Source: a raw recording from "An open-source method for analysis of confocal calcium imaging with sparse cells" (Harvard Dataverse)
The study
The authors propose a calcium imaging analysis using TrackMate, a Fiji plugin, to track neurons, detect regions of interest and extract fluorescence intensity. The three recordings share genotype and protocol; there is no control recording.

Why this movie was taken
It is example data for the method. It shows the head of a live three-day-old Drosophila larva, held in PBS between slide and coverslip. Ir21a-Gal4 drives GCaMP6m (green, brighter with more calcium) in dorsal organ cool neurons; the body outline and diffuse signal are probably autofluorescence. Single panel, 73 frames about 2.5 s apart, 0 to 180 s; no printed clock, pixel size and z spacing unknown. Logged temperature: 26.7 C until 30 s (frame 13), then cooling to 10.8 C at 60 s (frame 25), held at 8.9-10.5 C until 120 s (frame 49), then rewarming to 22.7 C at 150 s (frame 61); not recorded later. The log's pairing with this movie is inferred, its alignment good to about one frame. Each frame averages 16 z planes, so cells at different depths can overlap; smoothed, fixed contrast, gamma 0.75, some pixels clipped, no motion or bleaching correction.

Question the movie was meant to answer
Does fluorescence in these neurons change over the temperature protocol, and if so when and in which cells?

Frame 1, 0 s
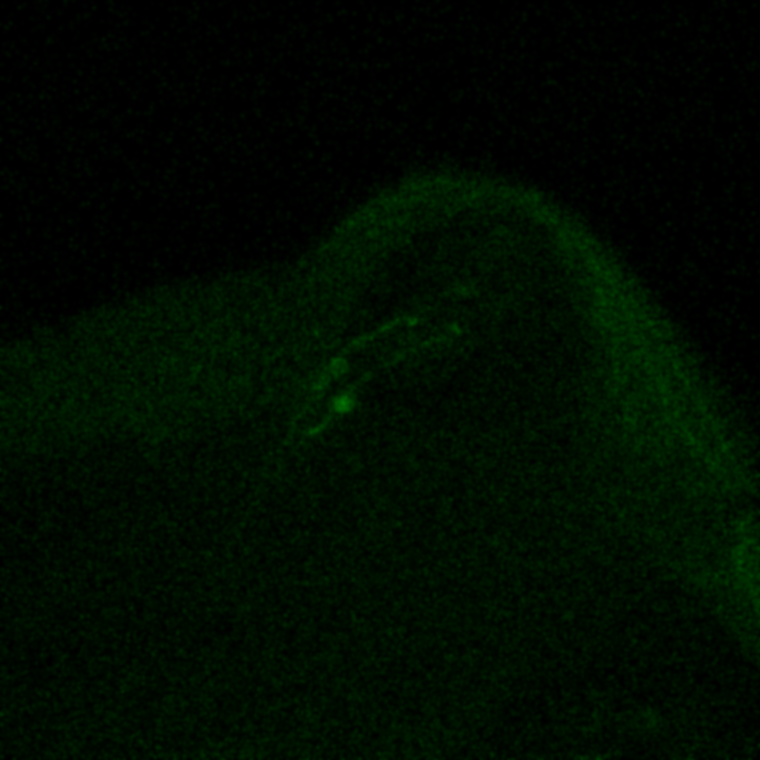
The Drosophila larva senses cooling at its head tip with a few dorsal organ cool neurons. Each is bipolar: a dendrite runs forward from its cell body and ends in a swollen 'dendritic bulb' that lies inside the larva rather than at the cuticle (PMC4851551), and an axon carries spikes back to the brain. Other work shows that these neurons need the ionotropic receptors Ir21a, Ir25a and Ir93a to respond to cooling (PMC4851551, PMC5052030). Their calcium rises as temperature falls and drops as it rises; in three-day-old larvae it declined only slightly when the cold was held for 60 s (PMC8055001). They may therefore report cold itself as well as its change. Here Ir21a-Gal4 drives GCaMP6m, so brightness follows calcium but also depends on how much sensor each cell holds. The protocol asks whether the neurons respond to the cooling ramp from 30 s, adapt during the cold hold and switch off on rewarming.

At 0 s, at a logged 26.7 C, the neurons are probably near rest. Two cell bodies are distinguishable, both dim; one is brighter, and the other is faint with a slightly darker centre, probably the nucleus, where GCaMP is sparse. Thin processes run from them toward the head tip and end in small brighter spots, probably the dendritic bulbs; a short process leaving the brighter cell on the opposite side is probably its axon. That cell's extra signal could mean higher resting calcium, more sensor or better focus; one frame cannot say which.

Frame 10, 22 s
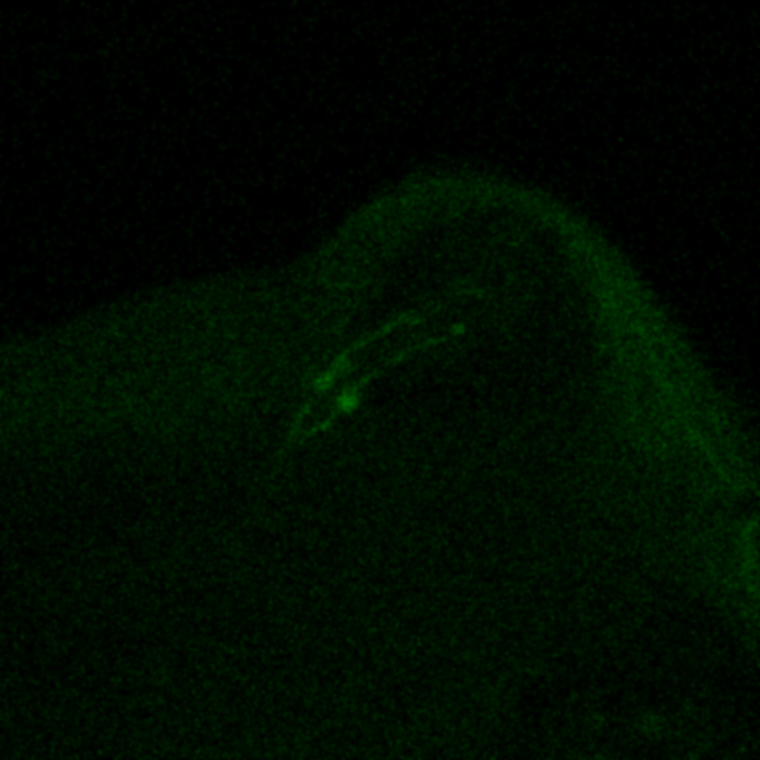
The cool neurons stay near rest, as expected while the logged temperature holds at 26.7 °C and gives them no cooling to report. The brighter cell body changes little, and no cell shows a sustained, clear rise, so this stretch serves as a baseline, though not proof of silence: GCaMP6m can miss sparse spiking.

The fainter neuron has a second, brighter patch on its axon side, intermittently distinct since early in the interval and now clear. It is probably a third cell body, partly overlapping in the projection, so my earlier count of two was likely too low; other work describes three cool cells per dorsal organ. A local swelling of a process remains possible.

The lower dendrite and its bulb-like ending are also easier to follow, and two probable axons converge behind the cell bodies. Because the head shifts slightly and these details vary between frames, movement through focus explains them better than a calcium response.

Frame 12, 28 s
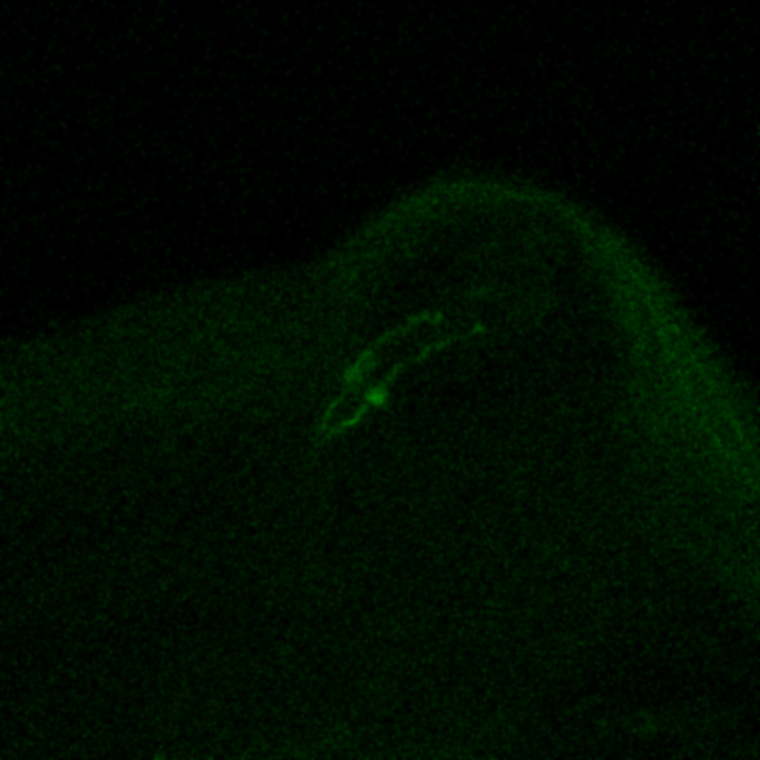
The cool neurons still show no convincing calcium response, which fits a cooling ramp that has not started by the log. The main event is mechanical: the live larva moves its head forward, probably by muscle contraction. The movement is strongest between 22 and 25 s, when the lower cell body travels about twice as far as its dendritic ending, and it continues more weakly to 28 s. The lower dendrite's span shortens by about 8%, nearly all in that first step, and the dendrites and axons look wavier, as flexible processes would if the tissue around them were compressed lengthwise, although tilting in depth could also foreshorten them.

The axons become clearer and by 28 s are slightly brighter than in any earlier frame, while the brighter cell body stays within its earlier range. Altered focus or more sensor packed along each shortened process could explain this; because the log is aligned only to about one frame, a first trace of cooling-driven spiking cannot be excluded.

The fainter pair now appears as two adjoining rounded lobes, the forward one with a darker centre. This strengthens the case for a third cell body over a local swelling. Their shared-looking dendrite ends in two small spots, possibly two bundled dendrites, though this remains tentative.

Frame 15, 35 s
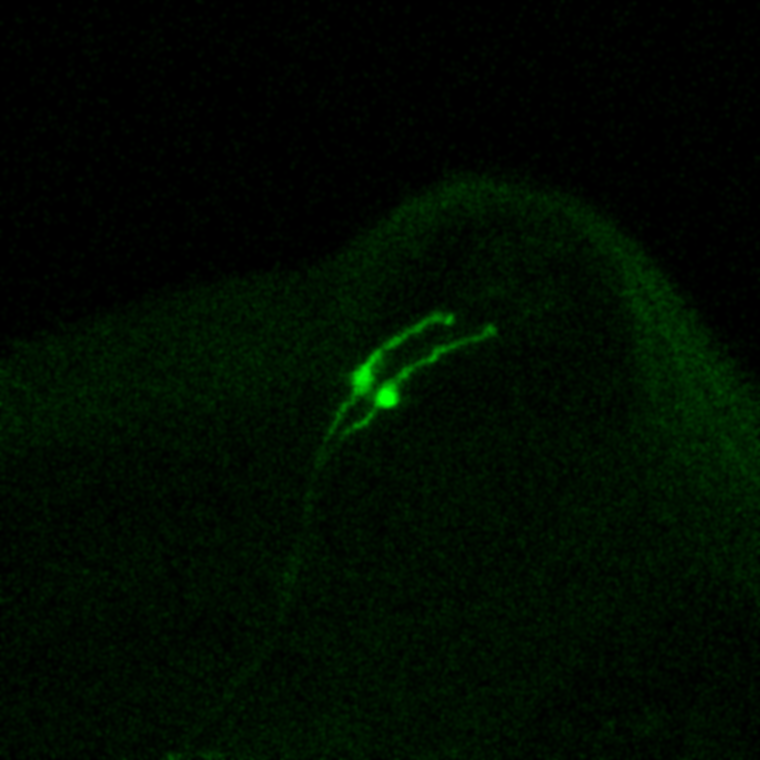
The cool neurons now respond to cooling: calcium rises as the logged ramp begins. GCaMP6m in the lower cell body nearly doubles between 28 and 30 s, triples by 32 s and approaches the display ceiling at 35 s, and the axons brighten from 30 s. The rear upper body follows closely. The surrounding tissue does not brighten, and although the head still slides forward a little up to 30 s, it then stays almost still while the signal climbs, so a focus or illumination change is unlikely to explain the rise.

The dendritic endings lag: they are unchanged at 30 s, scarcely brighter at 32 s and clearly brighter only at 35 s, with the dendrite shafts in between. Cooling probably opens Ir21a/Ir25a/Ir93a-dependent cation channels in the endings, and the depolarisation and spikes would admit calcium through voltage-gated channels in the cell body and axon first. The detectable calcium rise therefore need not begin where transduction does, although differences in sensor content or focus could contribute. The joined axons can now be followed far back from the head tip, probably along the nerve to the brain.

The forward upper lobe does not visibly share the rise, although at rest it was about as bright as the rear one. Unequal responses are therefore likelier than unequal sensor, if these are two cells; other work describes two fast A-type cool cells and one slower B-type cell, the most anterior, in each dorsal organ (PMC11459462). The brightest cell bodies may be clipped, hiding their true peak.

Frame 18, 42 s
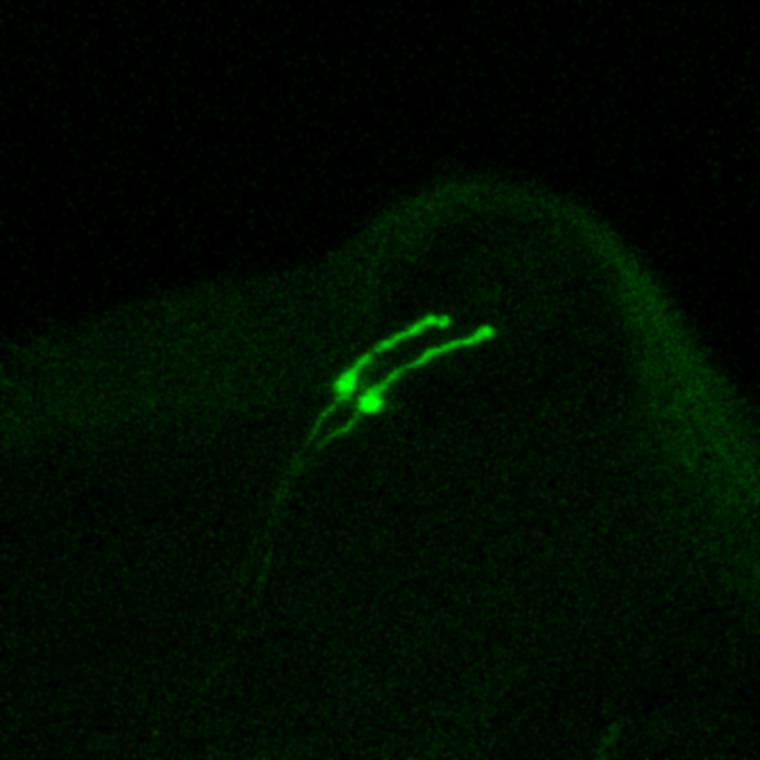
The cool neurons keep answering the cooling ramp, and the growing part of the response is now in the dendrites. GCaMP6m brightens along both visible dendrites and their endings, mostly between 35 and 40 s and only slightly after, until the endings approach the cell bodies in brightness. The endings thus catch up several seconds after the cell bodies. Calcium is probably accumulating near the site of transduction, entering through Ir-dependent channels if they pass calcium, or through voltage-gated channels opened by depolarisation. The cell bodies look close to the display ceiling, so their apparent plateau cannot show that they have stopped responding.

The head relaxes backward after 38 s: cell bodies retreat more than dendritic endings, and the dendrites straighten and lengthen, the lower by roughly a tenth. Stretching should dilute the sensor, so this brightening is not the packing effect suspected at 28 s. The distant axons fade, probably by leaving focus.

In the upper group the rear body dominates. The forward body is only a dim patch beside the rear cell's dendrite base, with no clear rise above its resting level.

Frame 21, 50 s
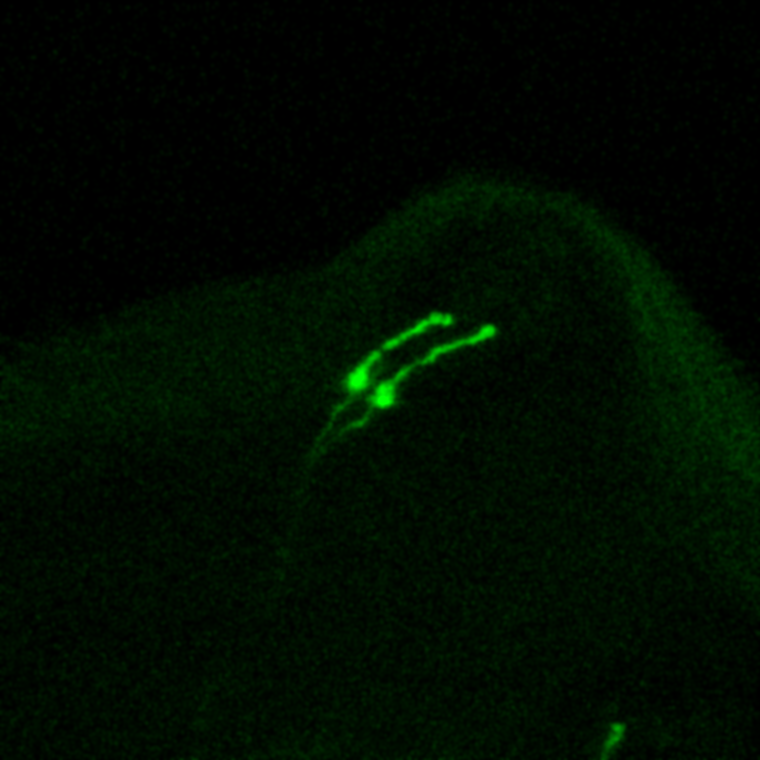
The cool neurons hold their calcium high while cooling continues, with no sign yet of adaptation. GCaMP6m stays strong in two cell bodies, the dendrites and their endings from 42 to 50 s without a clear further rise. Ongoing cooling probably keeps the Ir-dependent channels open, so calcium entry roughly balances extrusion, although sensor or display saturation could hide further increases.

The head pulls forward again: both dendrites shorten by about 7% between 42 and 45 s, then dendrites and cell bodies shift together. Packing of the sensor may therefore mask a small calcium decline.

The forward upper body stays a dim patch against the bright rear cell, so it still has no clear response. The lower cell body often shows two lobes, probably the body and a swollen dendrite base pressed against it.

A separate short process farther across the head is faint at 42 s and bright from 45 s. It is probably a dendritic ending of the opposite dorsal organ. It occupies nearly the same place in both frames, beside a faint patch that does not move, so it brightens in place through calcium or a change in depth rather than sliding into view.

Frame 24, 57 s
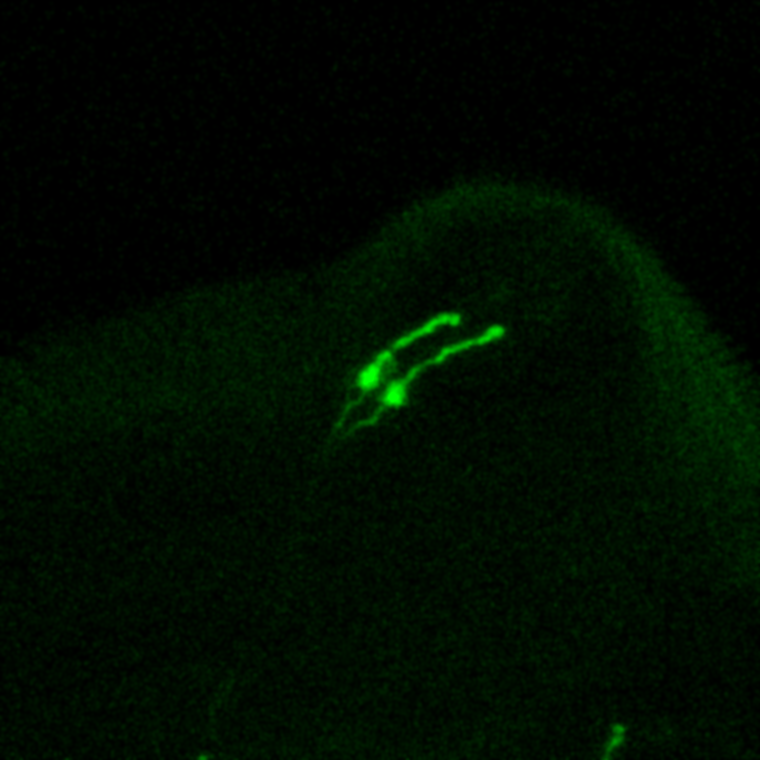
The cool neurons keep their calcium high as the logged cooling ramp nears its end. GCaMP6m stays strong in the lower and rear upper cell bodies, the dendrites and their endings without a clear rise or fall, so there is still no visible adaptation. This fits continued transduction drive while temperature falls, though clipping could hide modest changes in the cell bodies.

The forward upper body, dim until now, begins to brighten: by 55-57 s it is about twice as bright as at 50 s. This may be a third cool cell starting to respond late, near 12-13 °C, some 25 s after its neighbours; a shift in depth remains possible because the rise is still small.

The head eases forward, carrying the cells with it. The dendrites shorten only slightly, while the axons just behind the cell bodies bend more and their distant stretch fades by 57 s, probably by leaving focus rather than losing calcium. The lower body's two lobes merge, weakening any case for a separate cell there.

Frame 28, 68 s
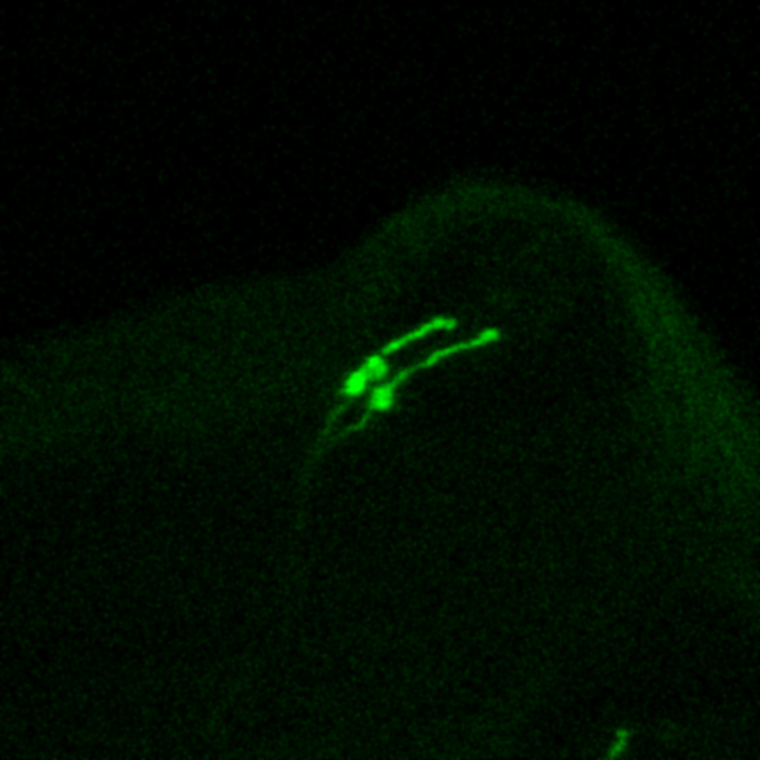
A third cool cell joins the response as the cold hold begins: the forward upper body brightens steadily from 57 to 68 s, roughly tripling, and becomes rounded with a slightly darker centre, probably the nucleus. At 65-68 s the head is in nearly the same posture as at 50-52 s, when this body was dim, so a delayed calcium rise explains it better than focus, although a change in depth alone cannot be wholly excluded. It lies farthest forward, as the slower B-type cool cell does (PMC11459462). That identity is tentative, because B-type cells in other work respond from about 26 °C, far warmer than here.

The other neurons keep their calcium high after the steep cooling ends at about 60 s. The lower cell body and the dendrite near its base dim slightly by 68 s, which could be the start of adaptation. The head also relaxes backward and the dendrites lengthen by roughly 5-10%, so diluted sensor or altered focus could equally explain it. GCaMP6m's slow decay would also delay any visible fall. The distant axons reappear as the cells move back, in step with focus.

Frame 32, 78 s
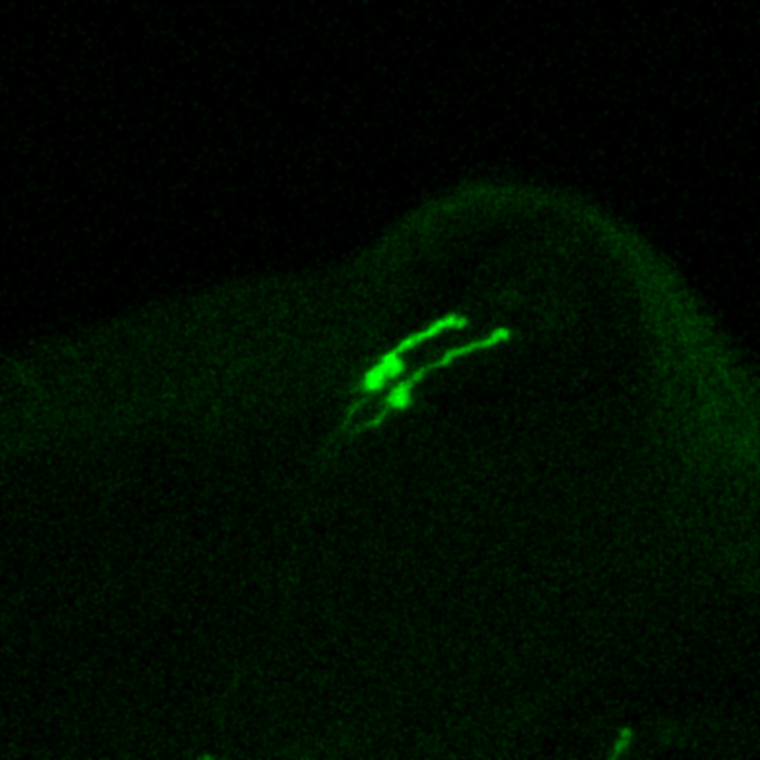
The cool neurons keep their calcium high some 18 s into the cold hold, well after the steep cooling ended. The forward upper body goes on brightening until about 75 s, when it matches the other cells, and stays bright as the head pulls forward. A rise that continues smoothly while the head first rests and then moves favours calcium over focus. In the other cells GCaMP6m stays strong, and the lower cell's slight dimming barely progresses, so adaptation at 68 s gains little support. The neurons may retain a tonic response to cold or to small residual cooling. Alternatively, channel drive may already be falling while calcium extrusion and sensor decay, both probably slowed near 10 °C, keep the signal up; clipping could also hide a decline.

The forward pull carries cell bodies farther than dendritic endings. The dendrites shorten by roughly 5-8%, so packed sensor could mask a small loss. The distant axon fades by 78 s, probably leaving focus.

The forward upper body now visibly joins the upper dendrite's base. With the two end spots, this fits two neurons with bundled dendrites, strengthening the count of three.

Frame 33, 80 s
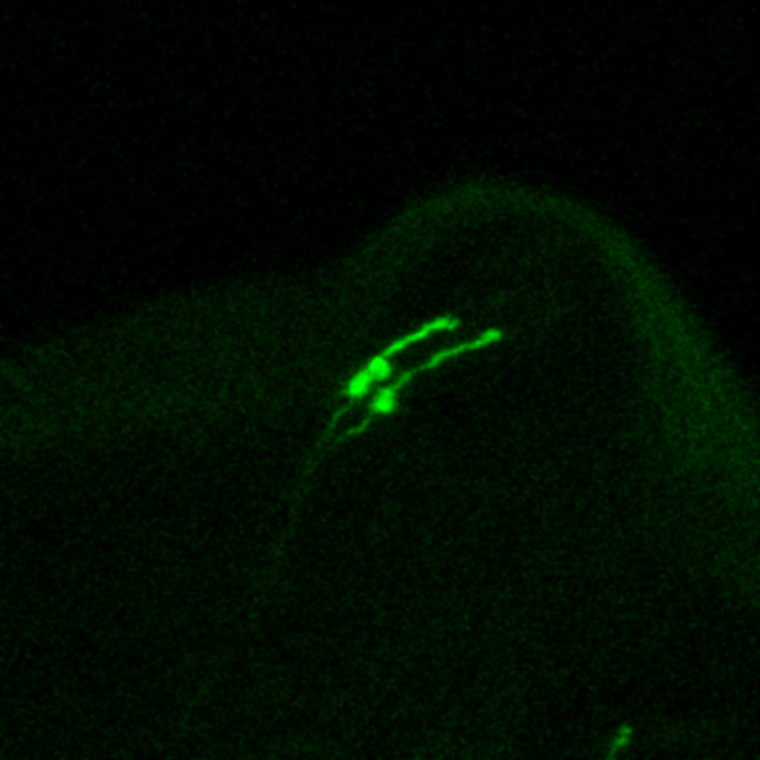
The cool neurons keep their calcium high about 20 s into the cold hold, and what changes over this single step is mainly mechanical. The head relaxes backward, carrying the cell bodies roughly twice as far as the dendritic endings, so the dendrites lengthen by about 5-10% and straighten. The endings are probably anchored near the dorsal organ at the surface while the cell bodies move with softer tissue behind it.

This reverses the packing suspected at 78 s, yet GCaMP6m stays strong in cell bodies and dendrites. Compression therefore was not hiding a large calcium loss. The dendrites look slightly thinner and dimmer, as dilution by stretch would predict, so this is not evidence of adaptation. The distant axon reappears, again in step with the backward movement, which favours focus over renewed spiking.

The upper group now separates into two rounded bodies with a notch between them, the forward one with a darker centre that is probably its nucleus. This further supports three cool cells.

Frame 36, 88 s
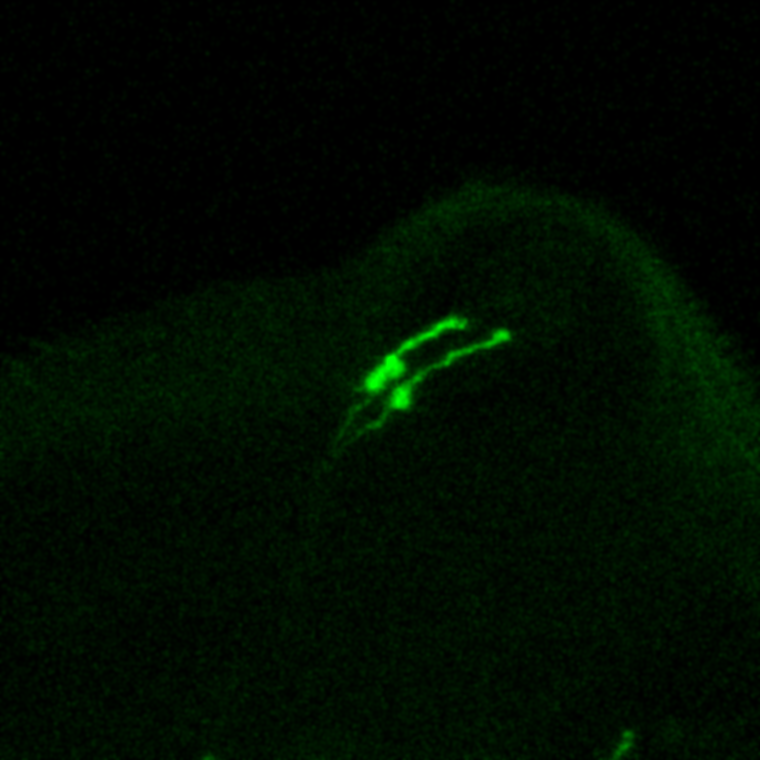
The cool neurons keep their calcium high nearly half a minute into the cold hold, with no clear adaptation. GCaMP6m remains strong in all three probable cell bodies, both dendrite tracks and their endings. This extends the sustained response, although slow sensor decay in the cold and clipping in the cell bodies still prevent separating continuing transduction from a lingering signal.

The larva draws its head tissue forward again, this time steadily over about 8 s. The cell bodies move roughly twice as far as the dendritic endings, so the dendrites shorten by about 7-8%, much as in the earlier forward movements, supporting a firmer anchorage at the dorsal organ. They do not clearly brighten as packed sensor should, which might mean a small calcium loss, but frame-to-frame variation is too large to tell.

The two upper bodies press or tilt closer, and the notch between them partly closes. The distant axon fades again with this forward movement, consistent with loss of focus rather than halted spiking.

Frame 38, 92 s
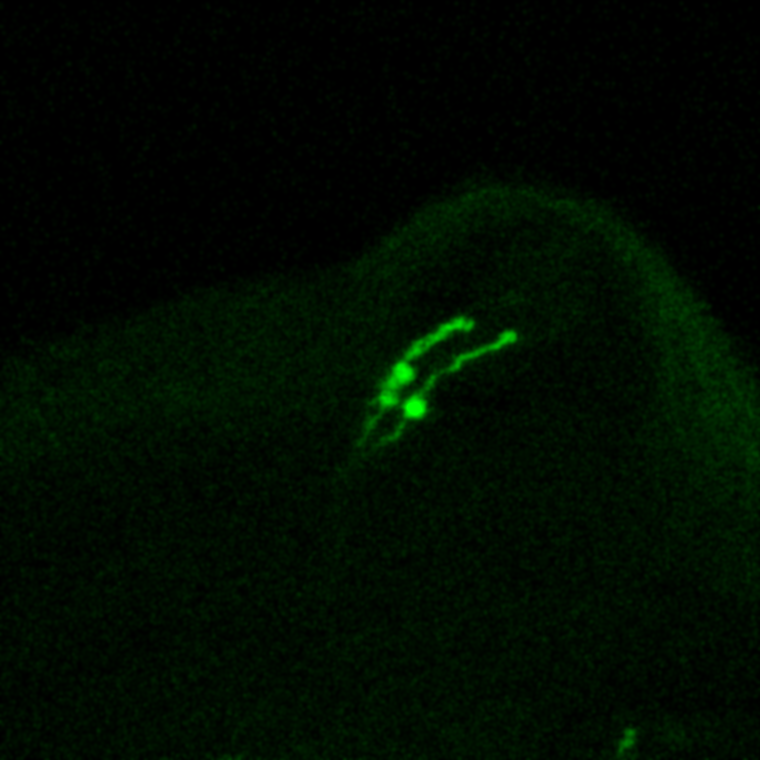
The cool neurons still hold calcium high about half a minute into the cold hold. The abrupt change between 90 and 92 s looks like the head twisting rather than another forward pull. The cell bodies swing forward and sideways toward the opposite dorsal organ, moving more than twice as far as the dendritic endings. The dendrites pivot without clearly shortening, consistent with the endings being held near the dorsal organ.

The rear upper body becomes smaller and dimmer while the lower one turns rounder and brighter. Such opposite changes within one frame, during a movement, fit cells rolling through focus better than selective adaptation. A calcium fall this fast would also be surprising for GCaMP6m near 10 °C, but clipping and a single frame leave it open.

The upper dendrite now widens and partly resolves into two parallel strands, which strengthens the case for two bundled dendrites and three cool cells. A dim bridge joining the upper bodies is probably the rear cell's dendrite passing its neighbour.

